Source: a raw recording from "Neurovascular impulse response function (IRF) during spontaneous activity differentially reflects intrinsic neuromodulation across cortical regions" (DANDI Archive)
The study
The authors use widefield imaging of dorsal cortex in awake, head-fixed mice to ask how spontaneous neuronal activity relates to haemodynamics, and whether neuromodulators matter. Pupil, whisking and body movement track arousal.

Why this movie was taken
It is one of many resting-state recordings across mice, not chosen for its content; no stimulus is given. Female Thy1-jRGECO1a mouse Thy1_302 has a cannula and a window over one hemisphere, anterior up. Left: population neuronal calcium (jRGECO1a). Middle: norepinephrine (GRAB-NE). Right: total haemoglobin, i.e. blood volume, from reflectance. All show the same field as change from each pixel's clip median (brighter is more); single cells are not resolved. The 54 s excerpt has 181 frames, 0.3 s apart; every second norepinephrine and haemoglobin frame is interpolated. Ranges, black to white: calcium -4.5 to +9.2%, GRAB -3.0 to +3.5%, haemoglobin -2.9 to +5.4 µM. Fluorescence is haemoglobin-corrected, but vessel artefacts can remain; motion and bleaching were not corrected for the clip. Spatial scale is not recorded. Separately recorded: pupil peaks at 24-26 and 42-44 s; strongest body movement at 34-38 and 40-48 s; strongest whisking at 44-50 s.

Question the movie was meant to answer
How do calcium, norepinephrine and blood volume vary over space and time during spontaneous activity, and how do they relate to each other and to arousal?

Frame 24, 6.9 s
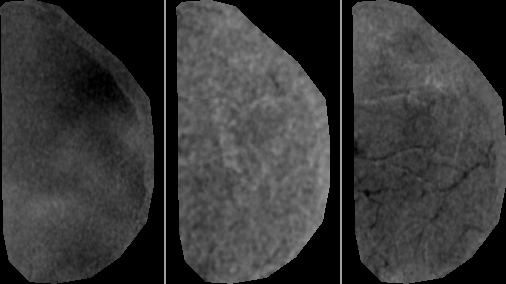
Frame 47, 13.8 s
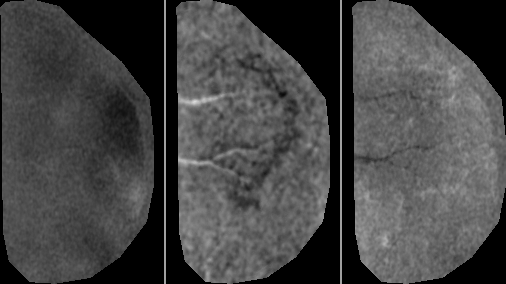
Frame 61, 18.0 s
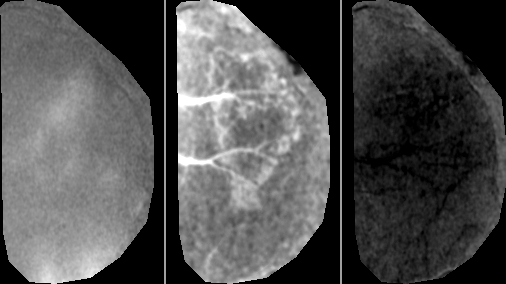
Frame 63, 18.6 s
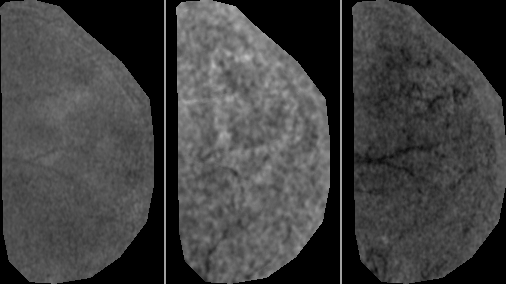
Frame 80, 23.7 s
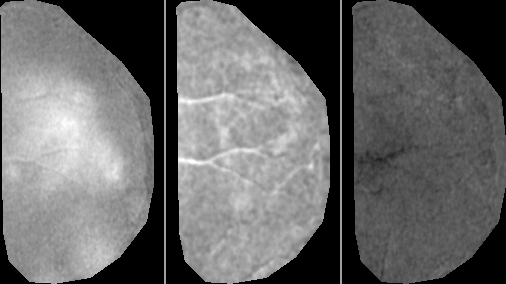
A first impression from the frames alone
One compact posterior-lateral population switches on repeatedly, often while its surroundings are quiet. A small calcium focus returns to almost the same place at 3.0, 9.0, 12.3, 16.8, 39.9 and 48.6-49.2 s, with nearby variants at 19.8 and 33.9 s. At 9.0, 12.3 and 39.9 s it is active while lateral or posterior cortex around it is deeply low, and the blood panel shows no matching vessel. At 39.9 s it precedes the large medial-central surge by 0.6 s, but other occurrences lead to no surge. It could be a small sensory or association area with its own thalamic input, a corticocortical hub that escapes a wider quiet state, or less likely an abnormally excitable site. The background does not predict a preferred point. Recurrence is seen; the cause is a guess.

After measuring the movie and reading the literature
A fixed cortical spot flashes in spontaneous activity
In one resting mouse, a small spot at the back and side of the cortex lights up briefly every few seconds at the same place in all three recordings opened, with a local blood response about a second later; why it does so is untested.

What failed comes first. The claim that the spot fires while its surroundings are quiet does not hold: with events defined free of shared activity, the preference passes in none of three recordings (p=0.058, 0.058, 0.87). An earlier definition passed in two of three. A lead over the medial surge holds in one of three. The absence of a blood match is wrong. Cause could not be tested: there is no sensory map, sound record, electrophysiology, raw reflectance or fine-scale behaviour.

What holds is the spot itself. In this clip 15 of 77 local calcium events fall within about 10 pixels of one point, against at most 10 by chance. The core site has 10 brief events of 2-4%; removing shared activity keeps all 10, with no matching dips. The first reader missed events at 20.7 and 27 s and merged two sub-foci about 13 pixels apart; in the second half of the clip the posterior one is stronger.

The spot is present in three of three recordings of this mouse. In the second, aligned vessels place it within about 2 pixels; in the third it lay 2 pixels from the predicted position, though it was not the strongest site there. In other mice it is established in none of two: one has a correlated bilateral pair of unproven homology, the other no dominant site.

Local haemoglobin follows local calcium by about 1 s in three of three recordings, beyond every one of 151 time shifts. Against this, the event-triggered blood rise was inside chance in the main clip, and in the second recording the best blood pixel lay elsewhere.

Could processing make this? Band-pass filtering favours compact spots, but the spot is visible in unfiltered frames, and random placement and dips are controls. Median subtraction cannot create brief focal events. Fluorescence haemoglobin correction could leave residues, but haemoglobin is small at lag zero. A 0.3 s sampling of a 10 Hz record hides true duration, and each 54 s excerpt is under a tenth of its recording, so rates are provisional. Higher local gain (1.35-1.6) may enlarge the events, and 66-80% of the spot's variance is shared activity.

The spot lies just outside an outline resembling the somatosensory body map. Auditory or lateral association cortex is a guess. An excitable site remains possible, but published interictal-like events exceed 10% and cover large regions. Known spontaneous activity already consists of regional motifs; what is left as new is one isolated example in one mouse. The source abstract does not mention it; the paper could not be opened.

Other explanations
1) Abnormally excitable (interictal-like) site, about 12%. For: one fixed site, brief, 0.19-0.28/s in the published 0.1-0.5 Hz range, dominant only in this cannulated mouse. Against: 2-6% rather than >10%, compact rather than large regions, variable amplitude, 0 of 2 Thy1-GCaMP6s (GP4.3) mice affected in PMC5604087 (different indicator). Not excluded: no electrophysiology.
2) Local expression or optical gain, about 12%. For: gain of the focus on its annulus is 1.35-1.61, and the same pixel is highlighted in all 3 recordings. Against: after removing shared signal, 7-11 events per recording remain and dips number 0, 0 and 1; a pure gain spot would also give dips. Gain may enlarge real local events.
3) Vessel, motion or correction artefact, about 5%. Against: round; stays with tissue when the field shifted about 6 px between runs; haemoglobin at lag 0 is small (r 0.16, -0.05, 0.06) and peaks later. Raw reflectance not available, so the first reader's refutation test could not be run.
4) Trigger of the medial surge: 1 of 3 recordings only.

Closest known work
PMC5328594 (opened in passages), nearest: spontaneous mesoscale activity in anaesthetised and awake mice forms a rich set of motifs; seed-pixel maps largely follow intracortical projections. Same: spontaneous regional events. Left as new: only the description of this particular isolated posterior-lateral focus and its local blood response in one mouse.
PMC5604087 (opened in passages): interictal-like events >10% dF/F over large regions, mostly antero-lateral, nearly always bilateral. Same: brief, recurrent, similar rate. Differs: larger and wider; 0/2 GP4.3 mice affected.
PMC11177117 (opened in passages): very similar imaging setup; 3-9% jRGECO1a contribution at 470 nm, a likely cause of the simultaneous small GRAB-NE blip.
PMC13326863 (opened in passages): spontaneous whisking/twitches modulate 6.3% of recorded auditory cortical neurons; a possible driver, cellular scale.
PMC6181368 (opened in passages): Thy1-jRGECO1a mice; no epilepsy or seizure match in passages returned.
PMC5550430 (abstract only): induced focal seizures and interictal events in visual cortex, far larger than normal responses.
PMC3928052 (cited; not available): spontaneous motifs defined by regional axonal projections; perhaps closer, not read.

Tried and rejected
Quiet surround as a rule: 0 of 3 (my earlier 2 of 3 depended on event definition). Another focus in rec_16137824 (73,90) showed the same preference (p=0.018). Medial surge trigger: 1 of 3. Local norepinephrine at the focus: simultaneous 0.1-0.15% blip against about 3% calcium, in the range crosstalk could give. Cross-mouse registration through GRAB outlines: patterns too different to trust. Literature: 9 searches, no report of this focus.

